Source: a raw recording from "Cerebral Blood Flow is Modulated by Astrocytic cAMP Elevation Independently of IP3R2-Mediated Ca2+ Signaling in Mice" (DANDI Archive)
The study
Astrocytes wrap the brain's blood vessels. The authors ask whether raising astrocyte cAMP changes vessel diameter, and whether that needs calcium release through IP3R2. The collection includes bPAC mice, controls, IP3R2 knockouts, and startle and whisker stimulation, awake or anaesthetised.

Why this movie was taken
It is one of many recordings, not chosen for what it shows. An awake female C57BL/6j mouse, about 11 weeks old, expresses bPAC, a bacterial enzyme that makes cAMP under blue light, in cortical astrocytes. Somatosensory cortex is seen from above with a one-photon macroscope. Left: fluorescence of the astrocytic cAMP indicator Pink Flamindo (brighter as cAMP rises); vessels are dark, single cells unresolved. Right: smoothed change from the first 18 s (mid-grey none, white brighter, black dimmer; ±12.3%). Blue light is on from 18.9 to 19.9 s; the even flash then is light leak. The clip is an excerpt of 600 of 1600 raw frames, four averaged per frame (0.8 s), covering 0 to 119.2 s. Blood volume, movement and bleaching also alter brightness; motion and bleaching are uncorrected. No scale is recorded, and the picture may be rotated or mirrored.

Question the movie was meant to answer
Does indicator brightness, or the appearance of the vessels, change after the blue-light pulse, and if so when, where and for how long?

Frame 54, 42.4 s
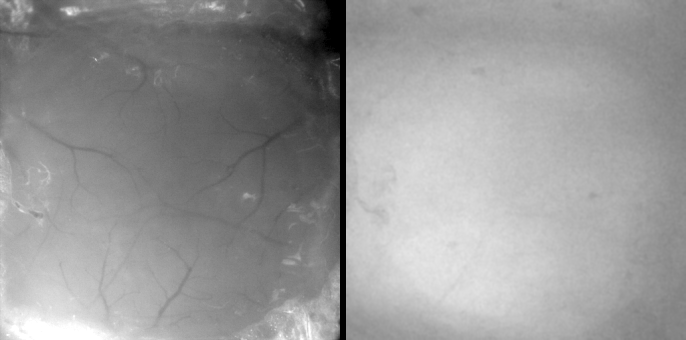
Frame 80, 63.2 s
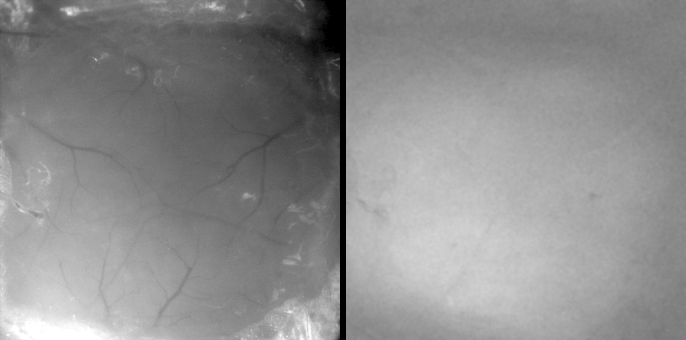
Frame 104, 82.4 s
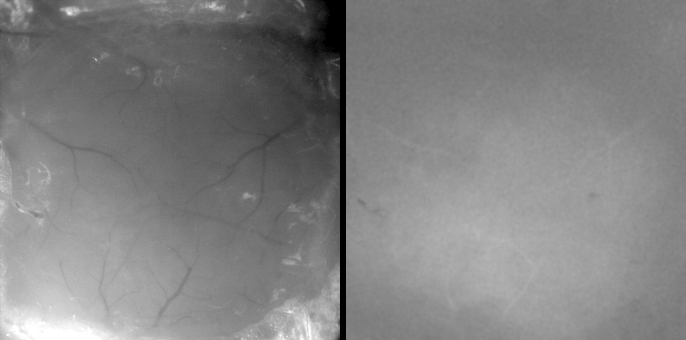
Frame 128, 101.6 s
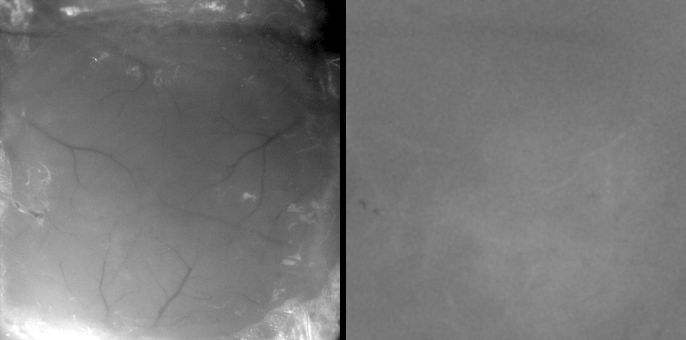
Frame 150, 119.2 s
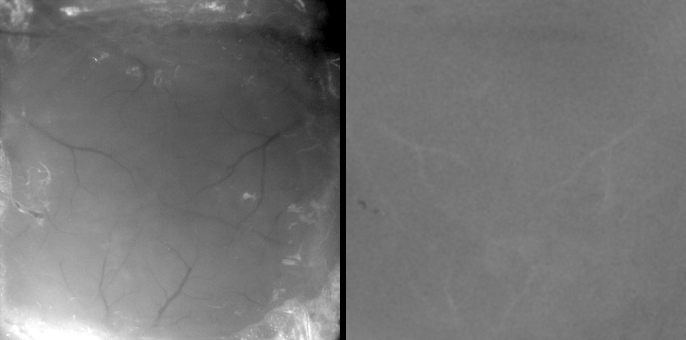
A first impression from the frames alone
The residual indicator signal moves across the cortex during decay: the early brightest side fades first. Seen: from 22 to 34 s the signal is strongest in the lower cortex on the side of the vessel opposite the forked one. By 88 to 98 s that side is near rest and the remainder lies in the centre and toward the forked vessel. Inference: one response fading with one time constant would keep its shape, so decay rate or a superimposed dimming must differ by region. Regional phosphodiesterase activity, bPAC dose, bleaching by uneven illumination or local capillary blood volume could do this. A dim sector first obvious at 77.6 s, next to a major vessel, particularly suggests local haemodynamics as an alternative.

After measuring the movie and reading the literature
Brightest cortex loses its cAMP signal early
After a flash of blue light raises cAMP in astrocytes, the left side of this mouse's cortex, which lights up strongly, goes dark before weaker regions, in the same pattern in all three recordings of this one mouse, but the recordings cannot tell whether it starts with less cAMP or clears it faster.

A one-second blue pulse brightens the astrocyte cAMP indicator over most of this cortical window, most strongly on the lower left. The first reader saw that what remains a minute later lies elsewhere, and that is correct. The upper left falls from +10.3% to -0.1% by 88-98 s while the centre, slightly dimmer at first, still holds +2.2% and the forked-vessel side +1.1%. The left-right difference changes sign at 78 s. Unsmoothed fluorescence shows the same reversal in counts, and movement is at most 0.05 px. Averaging four frames and excerpting cannot create a minute-long regional reversal, although one-photon images mix depths and scattered light.

The cause could not be settled. The tests needed, an indicator ceiling and graded pulses in one state, do not exist here, and the model test I could run is a tie.

The pattern repeats in 3 of 3 recordings of this mouse, awake and anaesthetised, with half-time maps correlating 0.90-0.93. It is therefore a stable property of one animal. In 0 of 2 other bPAC mice does the whole field reverse; one of them has a small bright core that becomes darker than its surround. Nor does the brightest area fade first as a rule: dim margins fade early too, and amplitude and half-time correlate positively in all 5 bPAC movies. The one control has no response, and its regions drift apart by 1.2 points over the interval against a swing of about 6-7 here. Bleaching may deepen the last point or two but does not make the movement. Pial vessel contrast changes similarly on both sides; diffuse blood volume was not measured.

The traces fall slowly and then faster, and simple regional exponentials fit worse than plateau-shaped curves in 5 of 5 bPAC movies. A near-saturated indicator would give this shape, with brightness reporting mainly labelled indicator, and fading time reporting cAMP load and clearance. That is inference. Given such a readout, regional load and regional clearance fit equally: 0.169 against 0.165 points in the main movie, load ahead in 3 of 5 movies and clearance in 2 of 5, all by tiny margins; letting both vary is better in all five. So the reader's regional decay rate is neither required nor excluded.

The source paper could not be found. The nearest opened work is the mouse heart, where cAMP peaks were alike but one region cleared faster through higher phosphodiesterase activity in females. What remains new is a stable regional order of fading in cortical astrocytes of one mouse, cause untested.

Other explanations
1. Local haemodynamics, about 0.08. For: blood absorbs, and pial vessel contrast does change after the pulse. Against: contrast of left, right and bottom vessels differs little between sides through the reversal, within about 0.2 points in any binned window; the left remains above the background strip at 88-98 s (-0.1 against -1.7); the map repeats under anaesthesia. Diffuse capillary volume was not measured. 
2. Uneven bleaching, about 0.05. For: uncorrected, and the control dims most centrally. Against: control spread 1.2 points (1.42 for the late tile range) against a swing of about 6-7. One control animal with a different expression map; bleaching may deepen the late sign reversal. 
3. Spread of cAMP to the right through gap junctions, about 0.03: the right side never rises in absolute terms, but a slow supply could be hidden in a falling signal. 
4. Movement or focus, under 0.02: shift at most 0.05 px, and the still anaesthetised movie agrees. 
5. Projection and processing, about 0.02 as full cause: four-frame averaging (0.8 s) and smoothing are too fast and too fine to create a 60 s broad reversal, and the excerpt starts before the pulse and only cuts off the tail; raw left-panel counts agree. One-photon imaging does sum over depth and scattered light, so regional traces are mixtures, and different depth mixtures could contribute to the shape differences; that part is not excluded.

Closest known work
Nearest: PMC9858506 (opened by passages), whole mouse hearts with a FRET cAMP reporter. Same: peak responses similar across regions, then faster cAMP decay in one region, attributed to higher phosphodiesterase activity in females. Differs: heart, noradrenaline, ratiometric sensor. Left as new: such a regional difference, stable over three recordings, in cortical astrocytes of one mouse, with a reversal of regional rank; cause unknown. 
PMC5544736 (opened by passages): Pink Flamindo with bPAC in HeLa cells; amplitude and duration depend on light duration; Kd 7.2 uM; in vivo astrocyte imaging without bPAC in the passages read. No regional decay there. 
PMC6981284 (opened by passages): astrocyte cAMP imaging in mice; cell-to-cell response differences; no decay map in those passages. 
PMC3169605 (opened by passages): PDE types saturate at different cAMP levels (HEK cells), relevant to non-exponential clearance. 
PMC12554215 (opened by passages): DdPAC in cortical astrocytes; no cAMP map in those passages. 
PMC10487464 (opened by passages): a similar macroscope set-up, Optoa1AR and Ca2+, no cAMP map in those passages. 
PMC12704752 (not opened; abstract): cAMP diffusion through gap junctions in follicles.

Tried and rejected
My own first conclusion, that a shared steepness with shifted midpoints beats regional clearance, is withdrawn. The rival used in a check (shared midpoint, regional steepness) is not what regional clearance under a saturating sensor predicts; the proper rival ties. 
Measurements against a load-only reading: clearance fits slightly better in 2 of 5 movies, including the main one; freeing both improves all 5; free steepness differs on the right (s = 26 against about 15-18 s in the anaesthetised movie). Free midpoint and steepness correlate 0.11 to 0.66 in the awake movies and 0.26 or -0.13 in the anaesthetised one depending on start frame, so this does not decide it either. 
Measurements against generality: half-time versus amplitude correlation is positive in 5 of 5 bPAC movies; the other two bPAC mice keep their regional rank (early versus 88-98 s 0.78 and 0.84), with reversals over 0.5 points in only 39 of 478 and 11 of 365 tile pairs. 
Other: the hole in rec_16130241 is dim throughout with near-constant area (2,770-3,006 px), so not core-first; the core in rec_16130223 is, going from +1.6 to -1.1 points against its ring, but its area estimate is insensitive before 84 s. The leak image is mixed with response and partly clipped, so is no dose map. Awake 1 s versus anaesthetised 3 s is confounded by anaesthesia. Subtracting the background strip was rejected because it responds too.

